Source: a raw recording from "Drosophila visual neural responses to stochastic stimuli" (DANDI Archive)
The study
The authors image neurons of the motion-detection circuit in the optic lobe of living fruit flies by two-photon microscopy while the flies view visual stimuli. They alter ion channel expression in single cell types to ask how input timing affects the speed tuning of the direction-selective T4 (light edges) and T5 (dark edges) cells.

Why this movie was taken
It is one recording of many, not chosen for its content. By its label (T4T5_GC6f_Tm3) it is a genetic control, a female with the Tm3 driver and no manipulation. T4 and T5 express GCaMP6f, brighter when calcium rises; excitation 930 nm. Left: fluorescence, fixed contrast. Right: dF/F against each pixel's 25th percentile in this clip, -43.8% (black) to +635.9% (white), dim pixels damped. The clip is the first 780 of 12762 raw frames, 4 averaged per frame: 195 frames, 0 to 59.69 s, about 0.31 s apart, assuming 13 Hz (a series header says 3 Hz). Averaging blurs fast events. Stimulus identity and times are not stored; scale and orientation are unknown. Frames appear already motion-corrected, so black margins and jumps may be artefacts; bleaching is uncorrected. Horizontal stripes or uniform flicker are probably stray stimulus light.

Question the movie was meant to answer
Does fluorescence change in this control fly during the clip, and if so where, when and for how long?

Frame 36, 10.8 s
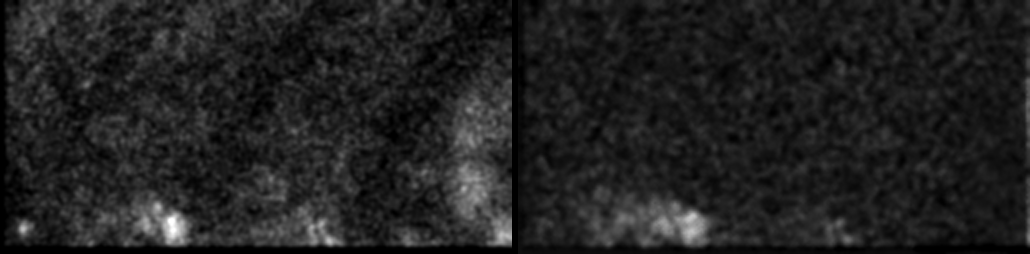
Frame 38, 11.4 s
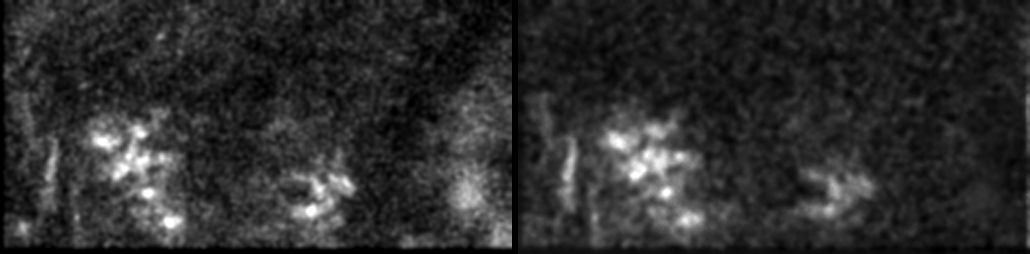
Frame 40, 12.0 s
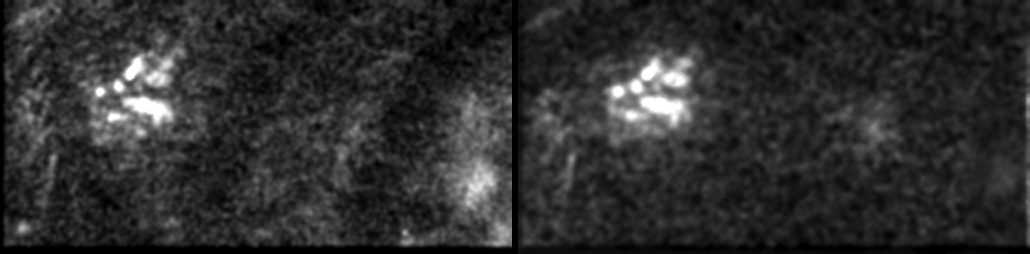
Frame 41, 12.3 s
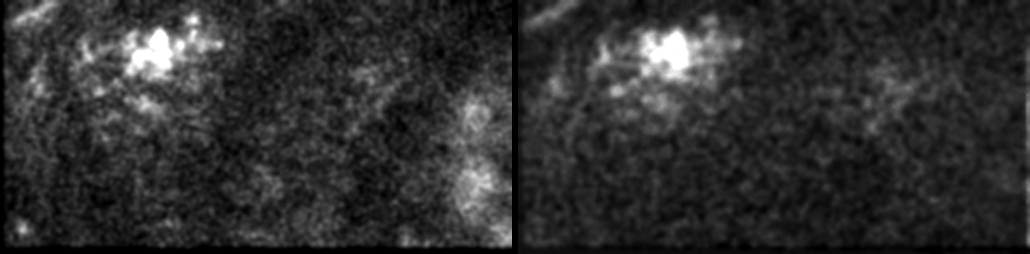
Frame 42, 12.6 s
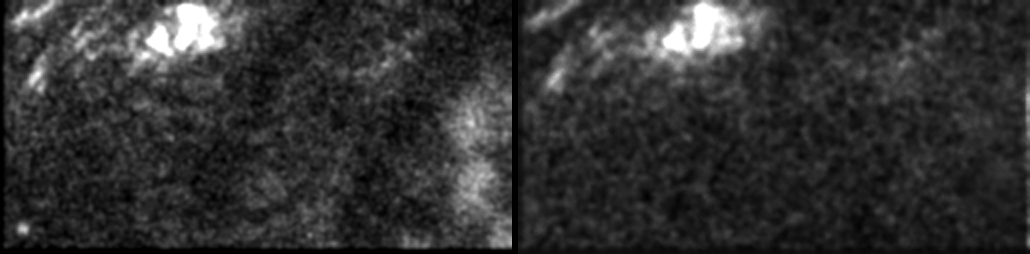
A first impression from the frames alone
Corner processes fire at a fixed phase of each probable light presentation, whichever way the wave then travels. By the notes, corner processes brighten at 8.0 s, 32.0 s and 56.3 s (frames 27, 105 and about 184), which is 78-79 frames apart. Each time the even background is beginning, or about to begin, to rise. The next main wave runs one way after 8.0 and 56.3 s and the opposite way after 32.0 s. A small receptive field crossed by a moving edge should be reached at different phases for opposite directions, so an equal phase suggests a response locked to stimulus onset or to the first luminance change. This partly contradicts the summary, which compared 8.0 s only with 36.3 s and read the shift as retinotopic. The same region is active again near 12.3-12.9 s and 36.3-36.9 s, also about 24 s apart, so it may have two direction-independent phases. T4 terminals are normally direction selective, so this could be onset-driven calcium in T4/T5 neurites, axons of other subtypes, or a stimulus feature not recorded here. The lit strands overlap only partly between events, and there are only three cases.

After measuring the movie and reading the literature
Corner fibres mostly follow the moving edge
Thin fibres in one corner do light up soon after each apparent light sweep begins, but they are mostly different fibres each time: of 15 separated bright spots, 6 switched between early and late when the sweep reversed and only 1 or 2 were early both times, which fits ordinary mapping of visual space better than a response to light onset.

The decisive tests, folding the whole recording and aligning it to a stimulus log or flashes, cannot be run here; this clip holds one reversal and a partial third sweep.

The first reader proposed that fibres in the upper-left corner fire at a fixed phase of every light presentation, whichever way the wave then travels. At region level that is right in 3 of 3 sweeps: the corner brightens from about frames 27, 105 and 184 as the background begins to climb. The signal is strand-shaped, and shifts are at most about 2 px.

Separating the strands changes the conclusion. Segmentation gave 18 segments, which I merged to 15 sites. At z>5, 6 of 15 are early in one direction and late in the other, 1 of 15 is early in both and never late, and 8 of 15 are unpaired and decide nothing. The clearest, at the top edge, starts at frame 27 in the upward sweep, 119 in the downward and 184 in the next upward. Its early shape in sweep 1 matches the late window of sweep 2 (r=0.78), not the early window (r=-0.08). The corner is early both ways mainly because different strands are early each time.

The whole field behaves alike: peak phases in opposite directions sum to about 25 frames, as one edge crossing fixed positions from either side would give. This holds in 2 of 5 other flies, both Tm3 controls, and not in the other 3, whose signals are weak or moving. The four main strands hardly respond when light falls. I infer, but have not seen, a reversing light edge and T4 identity.

Several measurements go the other way. Early maps of sweeps 1 and 2 in the left corner correlate at 0.54, just above the noise maximum of 0.47. Strand C has weak early events in sweeps 1 and 3; hand-drawn D is active in all windows. Strand B is early in all three sweeps and late in none, at z 12, 4.5 and 5; with its neighbour removed, sweep 2 is z 3.4-3.8, near the noise 99th percentile of 4.1. B may be an onset response, contamination, or an unrecorded stimulus feature. Four of five other flies have no pixel early in all three sweeps, though fields differ.

Frame averaging blurs timing by about one frame, far less than the 14-frame swap, and the fluorescence panel was used, not dF/F. Retinotopic T4/T5 responses to moving edges are established (PMC8769539). The source paper could not be opened. What remains is ordinary retinotopy blurred by grouping strands, with an unproven onset component in one or two sites.

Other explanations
1. Onset-locked, direction-independent calcium (the reader's reading). For the corner as a whole about 5%: 1 of 15 sites at z>5. As a minor component about 25%. For: B and the filament are early in both directions; a lower-right patch also brightens at 27-30 (z 16). Against: B drops from z 12 to 4.5 on reversal and is near noise after neighbour removal; the patch is absent early in sweep 2 (z 2.4); 0 such pixels in 4 of 5 other flies.
2. Neighbouring strands with different receptive fields blended (about 50% for the residual early overlap). For: brightest spot moves from y about 48 to about 72; parallel strands lie a few pixels apart. Against: a separate faint spot at B's place in 105-107, and B survives regression on C in sweep 1.
3. An unrecorded stimulus feature, such as a second edge or wrap-around, early in both directions (about 25% of the residual). Untestable here.
4. Light leak, motion or processing (about 2%). Signals are strand-shaped, survive surround subtraction, and shifts are 2 px or less. Four-frame averaging (0.31 s) blurs onset by about one frame, much less than the 14-frame early-late swap. Measurements used the left fluorescence panel, so the dF/F projection cannot create them. Display clipping could lower the brightest peaks but not move phases by 14 frames. The excerpt does limit the count to one complete reversal.

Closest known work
Nearest opened: PMC8769539 (passages): GCaMP6f in T4/T5 axon terminals, ON and OFF edges in eight directions, receptive fields mapped and retinotopically organised. Same: indicator, cells, edges, position-dependent response. Differs: terminals rather than corner neurites, known stimulus. Left as new: only a possible onset event in 1-2 corner strands, unproven.
PMC5582866 (passages): T4/T5 direction selectivity about 0.8 to ON and OFF edges, and single-position light pulses. Differs: no sweep-onset response in the passages read.
PMC5047565 (passages): topographic maps of T4/T5 terminals to gratings. Differs: gratings; no onset timing.
PMC8371135 (passages): receptive fields of T5 inputs; background only.

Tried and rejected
Whole-corner averaging looks onset-locked; rejected because it mixes strands. Dark sweeps as a further phase test: strands A-D nearly silent, so no second estimate. Early-pixel counts in the cac-RNAi movie are unreliable because motion blanks frames. Background autocorrelation gave no sharp peak at 78 (best near lag 81 for cycle 1 to 2; r 0.73 at 78), so 78 rests on strand and background onsets. Regressing C out of B did not abolish B in sweep 1 but left sweep 2 marginal. Searches found no onset response in T4/T5 neurites.

